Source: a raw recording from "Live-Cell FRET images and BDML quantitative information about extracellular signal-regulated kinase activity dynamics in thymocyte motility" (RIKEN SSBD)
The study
The authors use two-photon imaging of Lck-EKAREV-NLS mice, whose T-lineage cells carry a nuclear FRET biosensor of ERK activity, to study ERK activity and motility in thymocytes. The collection covers a lymph node, an explanted thymic lobe and thymic slices.

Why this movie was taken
It films T cells in the lymph node paracortex of a living mouse after intravenous anti-CD3e (50 ug), which stimulates the T cell receptor. The injection precedes the first frame by an unknown delay. Left panel: green, biosensor (CFP + FRET); magenta, tdKeima in non-T cells and autofluorescence; blue, probably collagen second harmonic; white, autofluorescent cells. Right panel, same field: FRET/CFP ratio from blue (1.33, lower ERK activity) to red (2.26, higher); brightness follows intensity. Channel identities are inferred. Colour in autofluorescent bodies and dim gaps does not report ERK. One optical plane, 840 nm, each panel 113 um wide; 6 frames about 5 min apart, 0 to 25 min from the first frame. Single moving cells cannot be followed between frames. The ratio is smoothed; drift and bleaching are uncorrected. No pre-injection frames are included in this file.

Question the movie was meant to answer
Does the FRET/CFP ratio in lymph node T cells change over time after anti-CD3e injection, and if so, when and in which cells?

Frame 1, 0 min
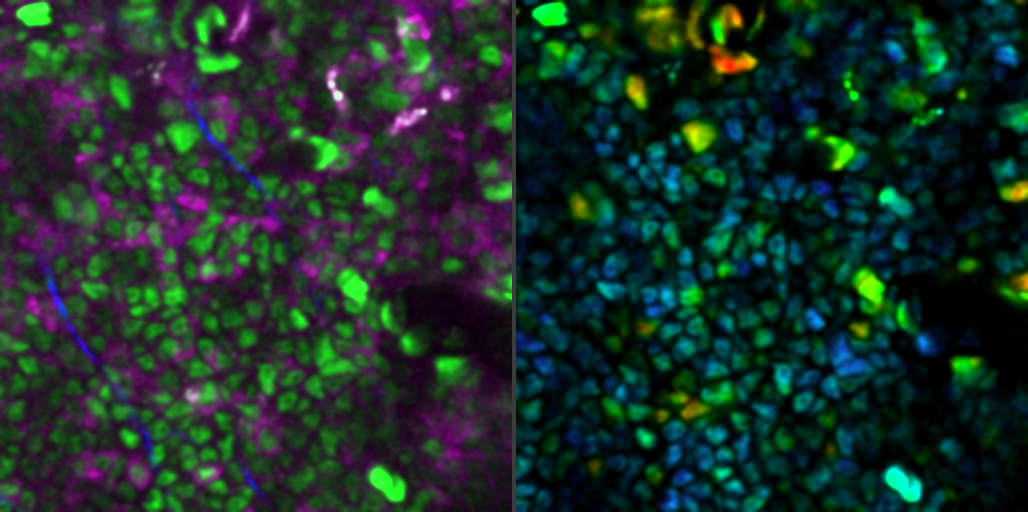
T cells pack this lymph node paracortex almost nucleus to nucleus, and because the Lck-driven biosensor is confined to nuclei, each small rounded or wedge-shaped profile is one T-cell nucleus. Between them lie tdKeima-bearing non-T cells, probably stromal and dendritic cells, and thin, probably collagen, fibres of the supporting network. The dark gap bordered by elongated bright cells may be a vessel or sinus.

In such tissue, T cells normally crawl along stromal networks, scanning dendritic cells for antigen. From other work, receptor engagement acts through Lck, ZAP-70 and LAT to activate Ras, MEK and ERK; active ERK reaches the nucleus, where phosphorylation folds EKAREV and raises FRET/CFP. Anti-CD3e bypasses antigen specificity by binding CD3 directly, so it could engage nearly every T cell the antibody reaches.

At this moment most small nuclei sit in the lower part of the ratio range, with scattered intermediate ones, so nuclear ERK activity is mostly low but uneven. The highest ratios lie mainly in larger, brighter bodies, whose identity is uncertain; where they are autofluorescent, their ratio says nothing about ERK. Antibody is already on board, so this is not a resting baseline: the T cells may not yet have responded, or may have passed an early peak.

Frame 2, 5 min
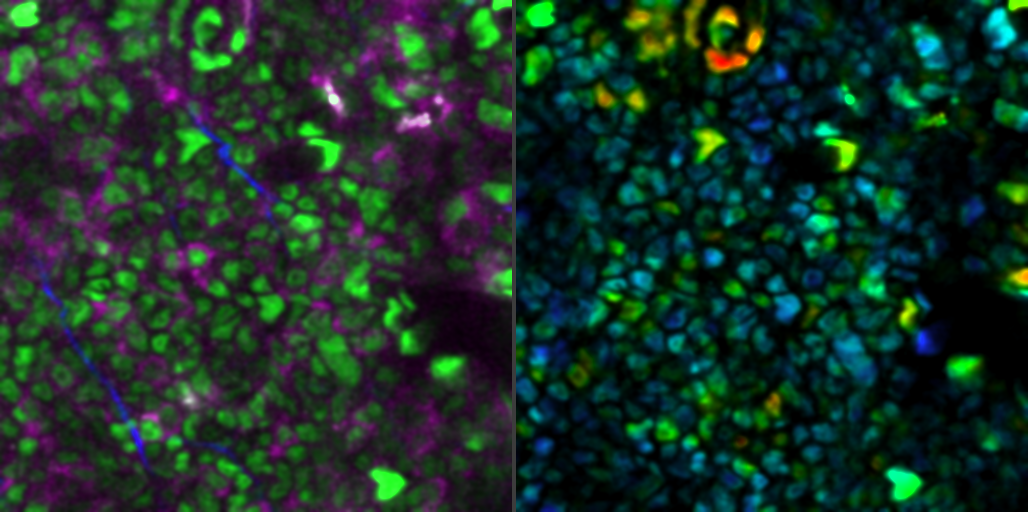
The T cells show no node-wide ERK response over these 5 minutes: most small nuclei remain low in ratio. Scattered nuclei with intermediate ratios, perhaps a few more than before, sit directly beside low ones. If anti-CD3e were driving most T cells in step, neighbours should rise together. This patchiness could instead reflect uneven antibody delivery or brief, unsynchronised ERK pulses in single cells, but different cells entering the plane could produce it too.

The mosaic of small nuclei has rearranged almost completely, as expected if T cells are still crawling. The fibres have also changed outline, so a focal shift contributes, and this pair of frames cannot show whether receptor engagement has arrested the cells.

By contrast, several large bright cells stay put, including the high-ratio ring and the crescent hugging a dark gap. Their curved fit around openings suggests vessel-wall or other resident cells, so they probably should not be counted in the T-cell response.

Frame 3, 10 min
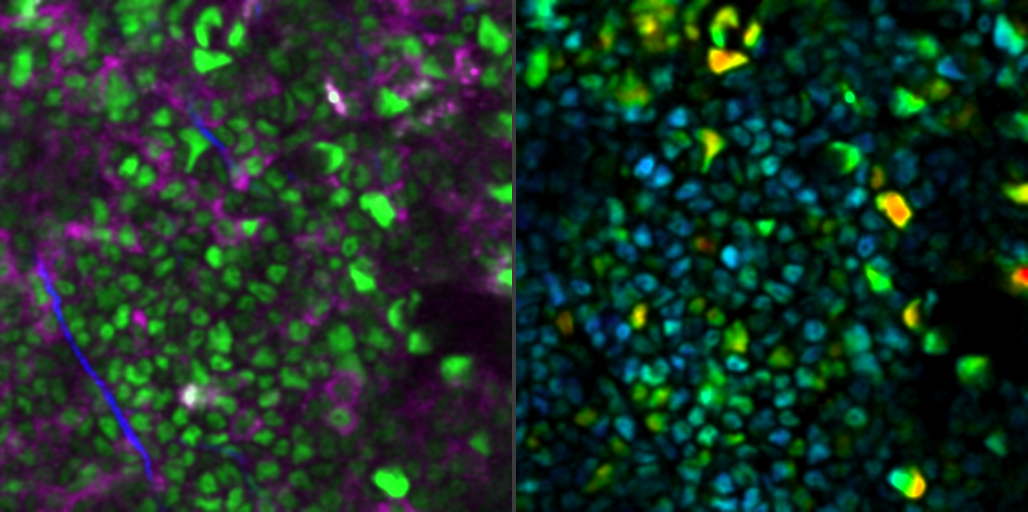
Most paracortical T cells still hold nuclear ERK activity low 10 minutes into the movie, so any response to anti-CD3e remains partial at best. The median ratio of about 250 small nuclei is essentially unchanged from 5 minutes (about 1.58 on a scale of 1.33 to 2.26). Intermediate nuclei are somewhat more evident below the centre, but low-ratio nuclei still lie among them. That could be the start of ERK activation where antibody arrives first or signalling is stronger, but a different set of cells in the plane would look the same.

The small nuclei are no rounder as a population than at 5 minutes, so their shapes give no sign that receptor engagement has stopped crawling and rounded the cells up. Nuclear shape is only an indirect guide to arrest, and the fibres and the gap beside the crescent-shaped cell have changed again, so the plane has probably shifted as well.

The most conspicuous high ratio belongs to a large, bright cell between that crescent and the dark cavity. A smaller, low-ratio profile occupied the same spot at 0 minutes and was faint at 5 minutes. ERK may have risen in one resident cell, or another cell may have entered the plane, and it may not be a T cell. The high-ratio ring of large cells goes the other way and falls slightly, so these larger cells do not respond together.

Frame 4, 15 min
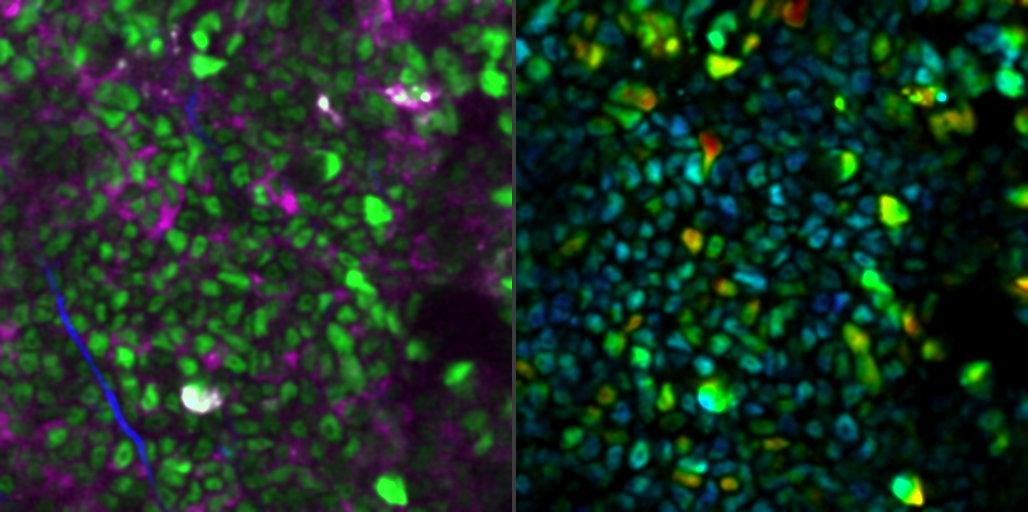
T cells now report slightly more nuclear ERK activity across the field: the median ratio of the small nuclei rises from about 1.58 to 1.61, the first step clearly larger than sampling noise, and fewer nuclei sit at the low end. Most T cells are still in the lower part of the range, and the few small nuclei at high ratios, some near the centre, stand out among lower neighbours. The patch below the centre has not grown into a spreading front. A small, unsynchronised rise in many T cells fits this better than a wave following antibody delivery, although different cells entering the plane could contribute.

The mosaic of nuclei has reshuffled again, as crawling cells would do; in other work T cells crawl along the reticular network at 10-15 µm per minute [PMC4755752], far enough in 5 minutes to replace every neighbour. The fibres shifted too, so arrest cannot be judged.

The large resident cells change in opposite directions: the bright cell above the dark cavity and the ring of large cells fall in ratio, while the tapering cell in the upper field and an elongated pair of bright cells near the cavity rise. A uniform imaging drift would not do that, but their identity is uncertain. The enlarged autofluorescent body, perhaps a macrophage, does not report ERK.

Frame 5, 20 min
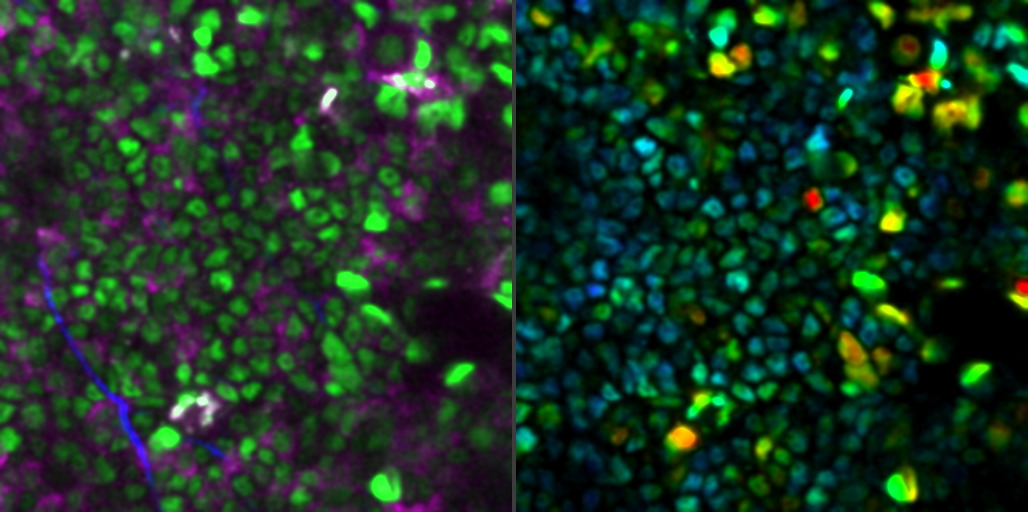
T cells keep the slight rise in nuclear ERK activity reached at 15 minutes: the median ratio of the small nuclei is about 1.63, no lower than before, around the centre as well as across the field. The few high-ratio small nuclei near the centre are no longer in the plane, but the population has not fallen back. Low nuclei remain common beside intermediate ones, so this is still a modest, unsynchronised change, and a slow anti-CD3e response is possible but unproven.

One compact, T-cell-sized nucleus above the centre has a very high ratio among low-ratio neighbours. It could be strong activation in a single T cell, but it has no traceable predecessor.

The clearest change is in larger biosensor-bearing cells. Several bright, high-ratio cells now press against an autofluorescent, probably tdKeima-bearing body in the upper field, where fewer and dimmer cells lay at 15 minutes. They may have gathered on a macrophage or dendritic cell, or come into focus around it. The elongated cells beside the dark cavity also rise further in roughly the same place, while a neighbour on the cavity border stays constant, so uniform drift is an unlikely cause. ERK may be rising in these cells, though their identity is uncertain.

The compact autofluorescent body below the centre now appears as a broken arc with a bright, high-ratio cell beside it, perhaps a macrophage changing shape, but the altered fibres again indicate some focal shift.

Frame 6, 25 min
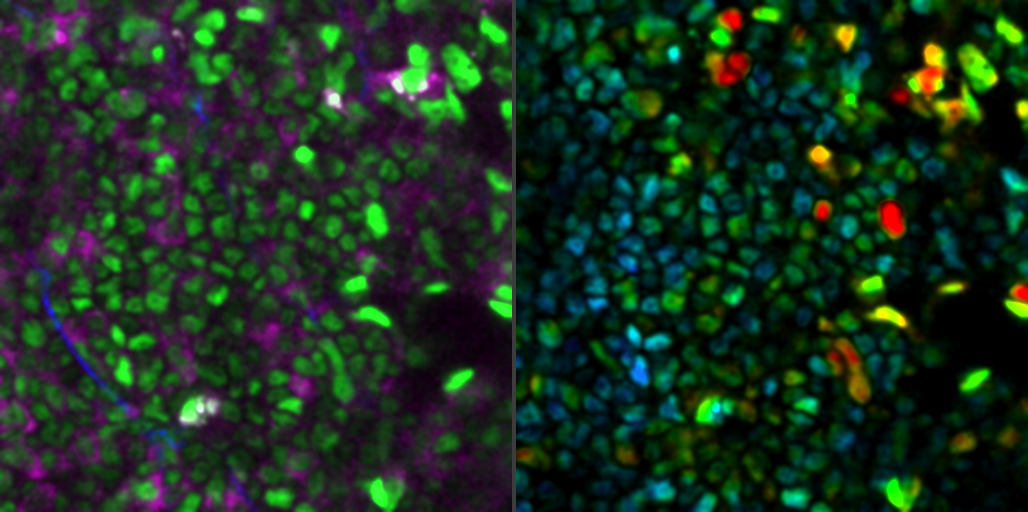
The T cells shift further toward higher nuclear ERK activity: the median ratio of the small nuclei reaches about 1.66, and nearly a fifth now exceed 1.8, against about an eighth at 20 minutes. The rise is clearest around the centre and toward the dark cavity and absent in most of the third of the field farthest from the cavity, so it is not uniform. Clearly low nuclei still lie beside higher ones, and most remain in the lower half of the range. A slow, graded response to anti-CD3e would fit, but autofluorescent bodies also read slightly higher in this frame, so part of this last step may be optical. No strong, synchronous activation appears, and an early peak before filming cannot be excluded.

The compact high-ratio nucleus above the centre probably persists, since a similar one lies only about 3 µm away. If it is the same T cell, its ERK stays high for at least 5 minutes in a nearly stationary cell, as strong receptor signalling might do.

The largest rises are in larger cells: a bright cell above the dark cavity climbs to a very high ratio almost in place, the elongated pair nearby rises further, and cells at the former ring return to high ratios. The group around the upper autofluorescent body stays high. Cells bordering the cavity change little, arguing against uniform drift. ERK may be increasing in these larger cells, but focal shift and their uncertain identity prevent assigning this to T cells.

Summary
T cells pack the paracortex nucleus to nucleus among tdKeima-bearing non-T cells and fibres. From other work, anti-CD3e engages the receptor complex directly and signals through Lck, ZAP-70, Ras and MEK to ERK; active ERK entering the nucleus raises the EKAREV ratio.

At 0 and 5 min most small T-cell nuclei reported low ERK activity, with scattered intermediate ones. Their ratio then crept upward without a clear reversal: the median of about 250 nuclei per frame went from 1.56 and 1.58 (0 and 5 min) through 1.58 and 1.61 (10 and 15 min) to 1.63 and 1.66 (20 and 25 min). Low nuclei remained beside higher ones throughout, and no wave spread through the tissue. One compact nucleus above the centre was very high at 20 min and probably again at 25 min.

Larger bright cells changed more, and not in step. An elongated pair near the dark cavity went from low at 0 and 5 min to high by 20 and 25 min; a ring of large cells fell until 15 min and was high again at 25 min; high-ratio cells surrounded an autofluorescent body in the upper field at 20 and 25 min. The mosaic reshuffled between frames, consistent with crawling, but focal shift and the 5 min interval leave arrest untested.

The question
The movie answers this partly. The ratio in small T-cell nuclei does change: the median rises by about 0.1 (6-7%) over 25 min, nuclei below 1.55 fall from 44% to 18%, and those above 1.8 grow from about 7% to 18%. The rise is gradual, clearest from 15 min, and appears in dim and bright nuclei alike; at 25 min it is strongest around the centre and toward the cavity. It is neither strong nor synchronous: most nuclei stay in the lower half of the range. A nearly stationary cavity-border cell rises by only about 0.04 and autofluorescent bodies show no steady trend before 25 min, so drift seems unlikely to explain it all, but bleaching, depth and changing cells are not excluded. The largest rises are local, in the elongated pair, a bright cell above the cavity (high at 10 min, lower at 15, very high at 25) and one T-cell-sized nucleus. Whether the larger cells are T cells is unknown. Without pre-injection frames, an untreated control or the injection delay, none of this can be attributed to anti-CD3e. An early peak may have been missed: in human T cells, ERK activation by soluble, cross-linked CD3 and CD28 antibodies peaked at 1-5 min, whereas bead-bound antibodies sustained it up to 90 min [PMC3842781].

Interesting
1. The T-cell population shifts slowly upward instead of switching on together. This could be weak ERK signalling as antibody reaches cells at different times, or a slow optical change. I am fairly sure of the measured shift, unsure of its cause. Pre-injection frames, an isotype antibody and a MEK inhibitor would test it.

2. The elongated pair near the cavity rises progressively, and large high-ratio cells surround an upper autofluorescent body late in the movie. These could be vessel-associated or stromal cells with unexpected biosensor expression, or enlarged T cells contacting a phagocyte. I am moderately sure of the local rises but unsure that the same cells persist. Z-stacks with CD31, CD3 and macrophage labelling would test it.

3. The compact high-ratio nucleus lies about 3 µm from its 20 min position at 25 min. It may be one nearly stationary T cell with sustained ERK activity. Confidence is low to moderate; imaging every 10–30 s with sparse labelling would show whether high ERK coincides with stopping.

4. The autofluorescent body below the centre is faint at 0 and 5 min, large at 15 min, an arc at 20 min and compact again at 25 min. It may be a macrophage reshaping or handling cell debris, but focal shift could mimic this. Confidence is low; z-stacks with macrophage and apoptosis markers would test it.

